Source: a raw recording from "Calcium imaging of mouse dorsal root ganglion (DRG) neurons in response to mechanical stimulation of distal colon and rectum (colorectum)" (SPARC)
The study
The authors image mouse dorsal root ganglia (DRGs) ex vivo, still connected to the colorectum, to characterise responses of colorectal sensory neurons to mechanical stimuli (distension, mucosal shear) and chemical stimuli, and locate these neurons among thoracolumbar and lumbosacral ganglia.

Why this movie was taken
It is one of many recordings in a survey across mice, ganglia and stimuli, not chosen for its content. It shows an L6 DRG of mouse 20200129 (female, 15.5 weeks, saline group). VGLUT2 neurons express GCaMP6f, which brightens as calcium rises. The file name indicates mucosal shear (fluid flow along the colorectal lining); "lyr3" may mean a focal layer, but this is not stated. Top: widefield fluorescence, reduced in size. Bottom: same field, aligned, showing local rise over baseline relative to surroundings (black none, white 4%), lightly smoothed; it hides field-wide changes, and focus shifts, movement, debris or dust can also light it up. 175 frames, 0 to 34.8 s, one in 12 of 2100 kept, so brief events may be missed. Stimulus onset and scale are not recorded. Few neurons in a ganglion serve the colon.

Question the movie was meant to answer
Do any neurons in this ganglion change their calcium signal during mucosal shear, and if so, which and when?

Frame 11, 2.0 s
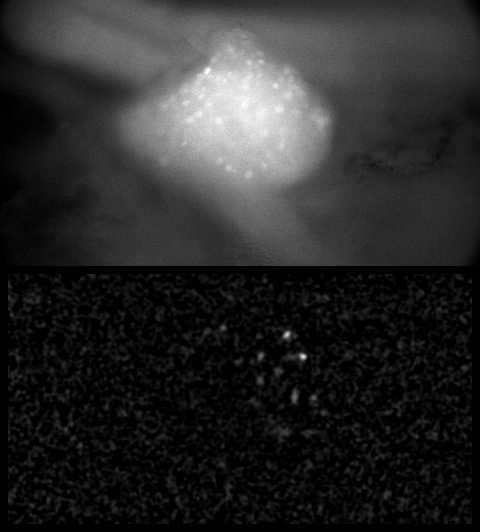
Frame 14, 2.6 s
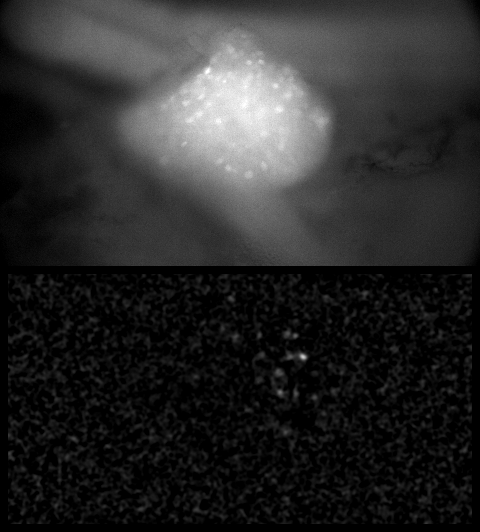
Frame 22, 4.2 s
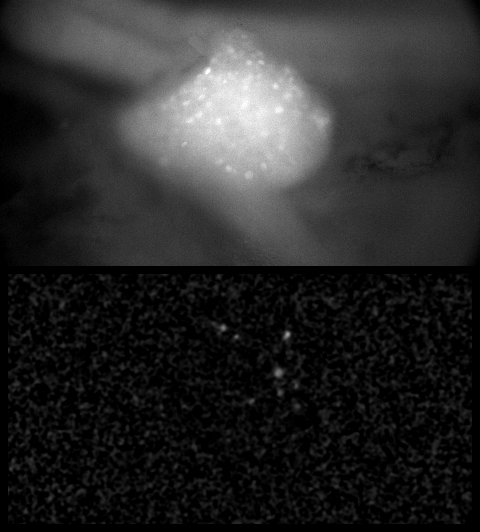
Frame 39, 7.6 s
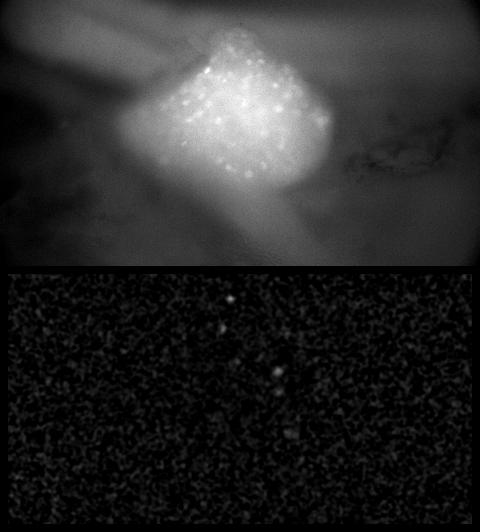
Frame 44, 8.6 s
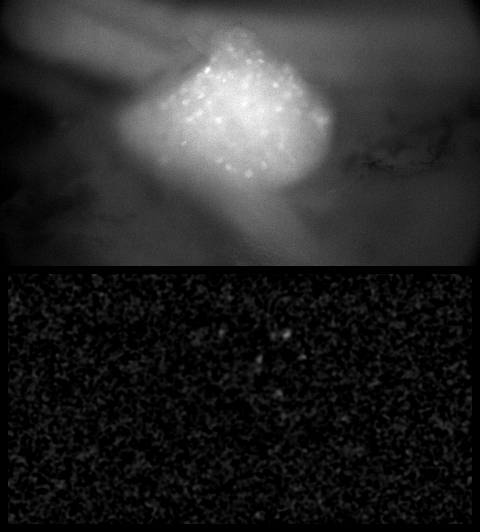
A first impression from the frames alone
A small neuron fires quasi-regular single-spike-like transients, then falls silent before the likely flow-off jump. Seen: 15 brief rises at one fixed place, at about 2.0, 3.0, 4.2, 6.1, 7.8, 10.0, 13.0, 15.0, 17.4, 19.0, 20.2, 21.6, 23.4, 25.2 and 26.8 s, then none to 34.8 s. From these times the mean interval is about 1.8 s with a coefficient of variation near 0.3, more regular than random firing, although the roughly 1 s decay hides short intervals and exaggerates regularity. Intervals are about 1 to 2 s before the 7.6 s jump, 2 to 3 s just after it, and 1.2 to 1.8 s from 17.4 s. The final silence of 8 s is more than four mean intervals and begins before the 29.5 s jump, so that jump cannot have started it. Known: some DRG neurons fire spontaneously, from the soma or the periphery. Inference: a slow pacemaker-like neuron whose rate is modulated and which then switches off. Flow may have slowed it transiently, but these few intervals cannot show that.

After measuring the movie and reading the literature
A ganglion neuron ticks, whatever the stimulus
One sensory nerve cell in a mouse spinal ganglion flashes about once every 1.4 to 2 seconds in five of six recordings, under both bowel stretching and flushing, is silent in the sixth, and in this recording stops for the last 8 seconds.

Not tested first: no full-rate frames, no spike recording, no stimulus-free movie, no nerve block. The cause of the rhythm and of the stop is therefore unknown, and everything below concerns one cell in one ganglion.

A spot on the upper-left flank of this L6 ganglion does what the first reader saw: 15 of 15 brief calcium rises occur at the listed times, then none for 8 s. They are in the raw fluorescence as well as the difference panel, about 2% each, rising in 0.2-0.4 s and recovering in about a second. The spot is compact, fixed and unrelated to motion. The source paper's single-spike transients last about 1.3 s, so single spikes or very short bursts are a fair inference.

The silence is real: 97% of injected events are recovered, and the largest quiet-period response is a third of the smallest event. Focus after the 29.5 s jump matches 2-7 s, when the cell was active. However, only 2.7 s of silence precede the jump and the cell had already paused 3.0 s, so a part played by flow-off stays open.

The same spot, within 0.2 px, ticks in five of six recordings: three of three distension and two of three shear. It ticks before the first tissue step that probably marks flow or pressure onset, and its ticks are not aligned between distension movies. This supports ongoing activity that does not need shear. Against a stimulus-blind cell: rates are lower in the two active shear movies (about 0.5 against 0.7 per s), and some early events in two distension movies are raised or fused. The sixth recording, lyr2_3 shear, has no events although 98% of injected ones are found and its focus resembles a movie in which the cell is active. Silence thus occurs in two of six recordings, once as a stop after a train.

Regularity is moderate. Interval CV is 0.24-0.44. With a 0.8 s dead time, three of five active movies are individually more regular than random and two are not; pooled P=0.0015. Sampling at 5 frames per s merges close events and favours apparent regularity, which the dead-time null only approximates.

Spontaneous activity in a few percent of DRG neurons is known (PMC6625980), and periodic firing is described in injured ganglia (PMC3081829). The source papers' text reports no such cell. What remains new is the timing of one re-identified neuron across stimuli, and a caution: low-rate transients during flow need a no-flow baseline before being called shear responses.

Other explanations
1. Shear-evoked mucosal afferent (the source's reading of <2 Hz transients). Against: ticking in 3 of 3 distension movies and before the first probable flow step in both active shear movies. For: none in this count; the event at 2.0 s follows a 1.7 s tissue shift. About 8%.
2. Peripheral rhythm (colonic contraction, pump). Intervals 0.6-4.0 s and no matching motion in the main movie; pump frequency unrecorded. About 8%.
3. Motion, focus or alignment artefact. Fixed spot, raw-panel confirmation, motion correlation near zero. <3%.
4. Random firing made to look regular by the roughly 0.8 s dead time. Fits 2 of 5 active movies individually; pooled P=0.0015 and peak heights in the main movie (CV 0.14) argue against it. About 15% for the regularity claim; it does not touch the ongoing-activity claim.
5. Final silence from loss of focus. Focus matches an active epoch; injected events recovered. About 3%.
6. Final silence due to flow-off at 29.6 s. The first 2.7 s are within the normal range, so this stays open. In lyr1_3 the cell gave 2 further events (28.4, 31.4 s) after its 26.6 s step but only 2 in 8 s, fewer than before, which neither confirms nor excludes slowing. About 25% for a contribution.
7. Non-neuronal cell. Disfavoured by VGLUT2-Cre and fast kinetics; not tested. About 3%.

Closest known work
Nearest: PMC6625980 (opened): spontaneous calcium transients in 14% of DRG neurons in awake and 4% in anaesthetised mice, citing about 3% spontaneously active in vitro. Same: uninjured ongoing DRG activity. Different: GCaMP6s, transients 5.8 s long, no single-spike-like timing in passages read. Left as new: interval timing of one re-identified L6 neuron across five recordings and two stimuli.
PMC7991386 (opened, source): same preparation, <2 Hz single-spike transients; treats them as shear-evoked.
PMC6513768 (opened): 791 afferents by distension and shear; no ongoing-activity passage found.
PMC3081829 (opened): 21 of 53 spontaneously firing A fibres of compressed rat DRG are periodic; same regularity, but injured.
PMC11017743 (opened): GCaMP6s spontaneous activity in inflammation, silenced by nerve lidocaine; so peripheral drive is a real option.
PMC12140901 (opened): vessel-driven clustered firing after injury; multi-cell, differs.
PMC4983623 (opened): spontaneous discharge of mouse gut afferents; no single-cell timing in passages read.

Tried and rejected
NNLS deconvolution overfitted (zero residual): unused. First merging simulation used a poor kernel and gave too few events: unused. Simultaneous focal planes: trace correlations between shear movies are near 0 at zero lag, so they are treated as separate recordings. The three distension movies share stimulus timing (site correlation 0.29-0.43), but the target traces there do not correlate with each other (-0.06 to 0.14), so the ticks are not time-locked to the stimulus. Focus as cause of the lyr2_3 silence: tip image matches lyr2_1 (r 0.988), where the cell is active, and injections into that raw trace are recovered (this tests noise, not focus). Among sites with 14 or more panel events in the main movie, this one has the lowest interval and height variability (4 others not formally tested). The all-site sheet of a check was too small to read; only its numbers were used.

